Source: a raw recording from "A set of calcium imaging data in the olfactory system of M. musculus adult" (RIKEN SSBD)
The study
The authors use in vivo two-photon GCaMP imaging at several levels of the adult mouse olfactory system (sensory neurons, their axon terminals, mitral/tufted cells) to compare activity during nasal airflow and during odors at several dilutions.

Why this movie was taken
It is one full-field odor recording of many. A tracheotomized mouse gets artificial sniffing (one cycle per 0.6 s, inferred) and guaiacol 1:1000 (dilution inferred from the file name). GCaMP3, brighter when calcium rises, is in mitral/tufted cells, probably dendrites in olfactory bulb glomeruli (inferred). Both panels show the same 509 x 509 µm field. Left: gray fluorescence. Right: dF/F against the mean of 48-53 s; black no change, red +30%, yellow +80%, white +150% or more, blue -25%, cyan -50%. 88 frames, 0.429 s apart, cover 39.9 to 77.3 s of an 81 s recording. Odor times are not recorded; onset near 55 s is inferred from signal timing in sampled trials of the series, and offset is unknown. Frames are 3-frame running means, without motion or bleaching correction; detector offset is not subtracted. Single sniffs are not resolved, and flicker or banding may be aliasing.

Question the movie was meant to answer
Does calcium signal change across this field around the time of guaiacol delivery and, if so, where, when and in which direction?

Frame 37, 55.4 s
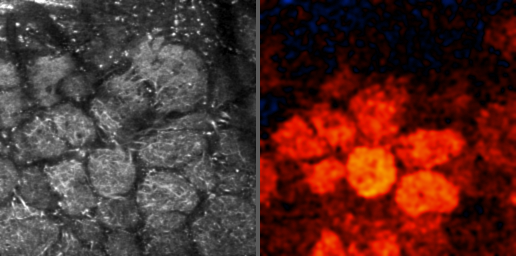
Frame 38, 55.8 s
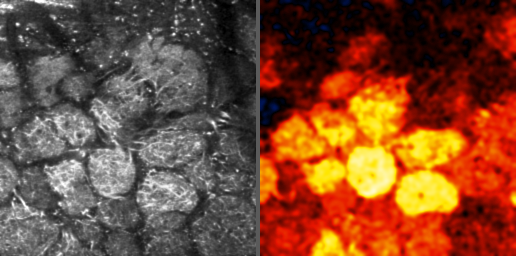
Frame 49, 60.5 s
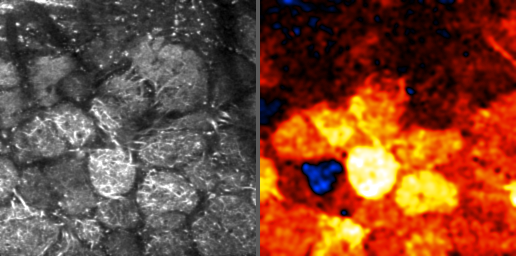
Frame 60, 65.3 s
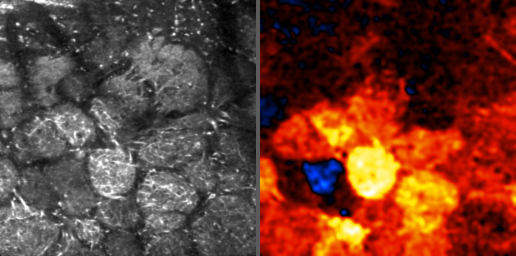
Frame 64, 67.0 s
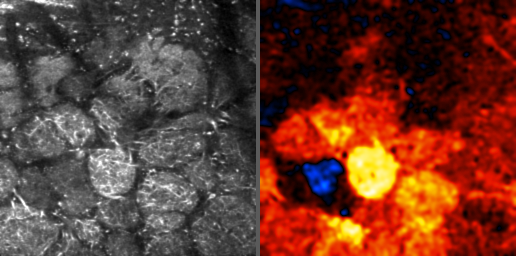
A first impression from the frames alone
One glomerulus reverses from strong excitation to suppression that outlasts the odor. Seen: its tuft rises with its neighbours at 55.4-56.2 s (notes: nearly +120%), collapses by 58.0 s, crosses reference near 58.8 s, and stays negative with a sharp outline to the end (about -24% at 77.3 s) while touching strongly excited tissue. It shows no rebound when the other glomeruli fall. Inference: drive that first reaches this tuft is later cut below its airflow-driven level. Depolarization block of one receptor class, run-down of its axon terminals, or targeted periglomerular or short-axon inhibition could do this. The lack of rebound more than 9 s after the fast decline fits a slow state such as terminal depression or lasting block better than fast inhibition alone.

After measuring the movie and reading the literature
Odor burst silences one glomerulus, including its sniff rhythm
In one small relay station of the mouse smell center, in three of three trials, an odor causes a burst of about three seconds, after which calcium falls below its starting level and a flicker at the expected sniff-related frequency almost vanishes, with neither returning in the ten seconds filmed after the neighbors switch off.

First, what is missing. There is no blank, no dose series, no sensory-axon recording, no pump trace and no readable source paper. Cause and odor specificity are therefore untested.

Mitral and tufted cells send a dendritic tuft into one glomerulus, driven by axons of one receptor type. Clean airflow alone drives some of these channels, so a tuft can have a sniff-paced rhythm to lose.

What is seen: in 3 of 3 trials of one field, one tuft jumps to +1.4 to +1.5 dF/F at 56.2 s, crosses its reference by 58.8 s and sits at about -0.3 at the end (-24% on the color scale, the gray panel stretching the drop). Neighbors switch off near 67-68 s; this tuft does not rebound, and takes only a small further dip that may be optical spill.

At this frame rate a 0.6 s cycle should alias to 0.66 Hz. Of 22 regions, 11 show clear ripple there before odor. In this tuft it falls to 2-5% of its pre-odor size after odor, in every trial; in the other 10 it never falls below 20%. An odor-unresponsive glomerulus keeps 71-90% during and 87-110% after odor, so airflow did not stop. That the ripple is sniffing is inferred from frequency alone.

Could processing make this? The 3-frame mean shrinks such ripple about fivefold, but equally before and after. The display blur and gamma act equally too. A 30% lower baseline cannot by scaling remove 95% of ripple, though GCaMP3 is less sensitive at low calcium and could hide a remnant. Drift is at most 0.35 px, but late fine structure changes somewhat more here than in an unresponsive glomerulus, so slight defocus is not fully excluded.

Against singling this tuft out: ripple weakens partly in several others, and another small glomerulus collapses as fast without going negative.

I favor loss of sensory input (about 0.45): glutamate imaging links MT suppression to reduced input, and habituation has been traced to the periphery. But more strongly excited glomeruli keep their rhythm, and one study found MT suppression eliminated by ionotropic glutamate block. Sustained circuit inhibition is nearly as likely (0.35), since several neighbors stay excited to the end. Block of the mitral/tufted cells themselves is unlikely because calcium falls below baseline.

Nearest known result: PMC8059884, where 3.5% of glomerulus-odor pairs are biphasic. What remains new in the passages read is the lasting near-loss of the airflow-paced signal. Imaging axons and tuft together, fast enough to resolve sniffs and across dilutions, would decide: input loss predicts that the axon rhythm goes too.

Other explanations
1. Sustained circuit inhibition of this tuft, about 0.35. For: models and dose series of MT glomeruli; APV+NBQX result; round, R2 and bottom glomeruli stay at about +0.3 to +0.7 to the end and could maintain it. Against: no visible release when most excited neighbors switch off.
2. Run-down or presynaptic block of axon terminals with sensory neurons still firing, about 0.1. Against: nerve-evoked responses did not habituate; MT suppression persisted under GABA-B block.
3. Depolarization block of the mitral/tufted cells, about 0.04. Against: should hold calcium up, but it falls below baseline (inference).
4. Receptor-level inhibition by guaiacol alone, about 0.02. Against: strong excitation first.
5. Artefact, about 0.04: focus shift, bleaching. Against: sharp glomerular outline, 3 of 3 trials, neighbors not affected alike.
Caveat on all: GCaMP3 responds weakly at low calcium (established knowledge), so small surviving ripple could be hidden by the lower calcium level. Near-abolition of the signal is seen; complete loss of input is not.

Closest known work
Nearest, PMC8059884 (opened): glutamate imaging on MT dendrites; 3.5% of 748 glomerulus-odor pairs (26) biphasic; MT calcium suppression usually with reduced glutamate; high dose gives strong adaptation. Same: excited-then-suppressed glomerulus. Left as new: near-loss of the clean-air rhythm, lasting at least 10 s past neighbor switch-off, in 1 of 11 rhythmic glomeruli.
PMC8578712 (opened): MT suppression survives GABA-B block, eliminated by APV+NBQX.
PMC11908152 (opened): MT glomeruli whose response falls at high dose, explained by inhibition; across doses, not time.
PMC6597857 (opened): suppression of ongoing MT activity is seen only when baseline activity is high, and some tufted cells follow clean-air inhalation; agrees with the high baseline rhythm here. No lasting erasure in the passages read.
PMC4585128 (opened): peripheral habituation of MT glomeruli.
PMC5719977 (opened): mitral cells adapt to about half of peak over 15-40 s, more if initially strong.
PMC4219419 (opened): tufted cells adapt quickly; mitral cells have diverse slow dynamics.
PMC13116878 (opened): basal glomerular activity partly airflow-driven and able to decrease.
PMC5890244, PMC9352350, PMC7335155 (opened): no matching case in the passages read. Inagaki 2020 is cited in checks but was not opened.

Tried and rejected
Drift, clipping, duplicate frames and baseline trend as full explanations. A first alignment of the other trials had the wrong sign; corrected in a check, and the numbers here come from aligned data. Special early onset: rejected, R2 rises as early. Unique fast collapse: rejected. A global post-odor loss of rhythm: rejected as sufficient. One last search was refused at the limit.

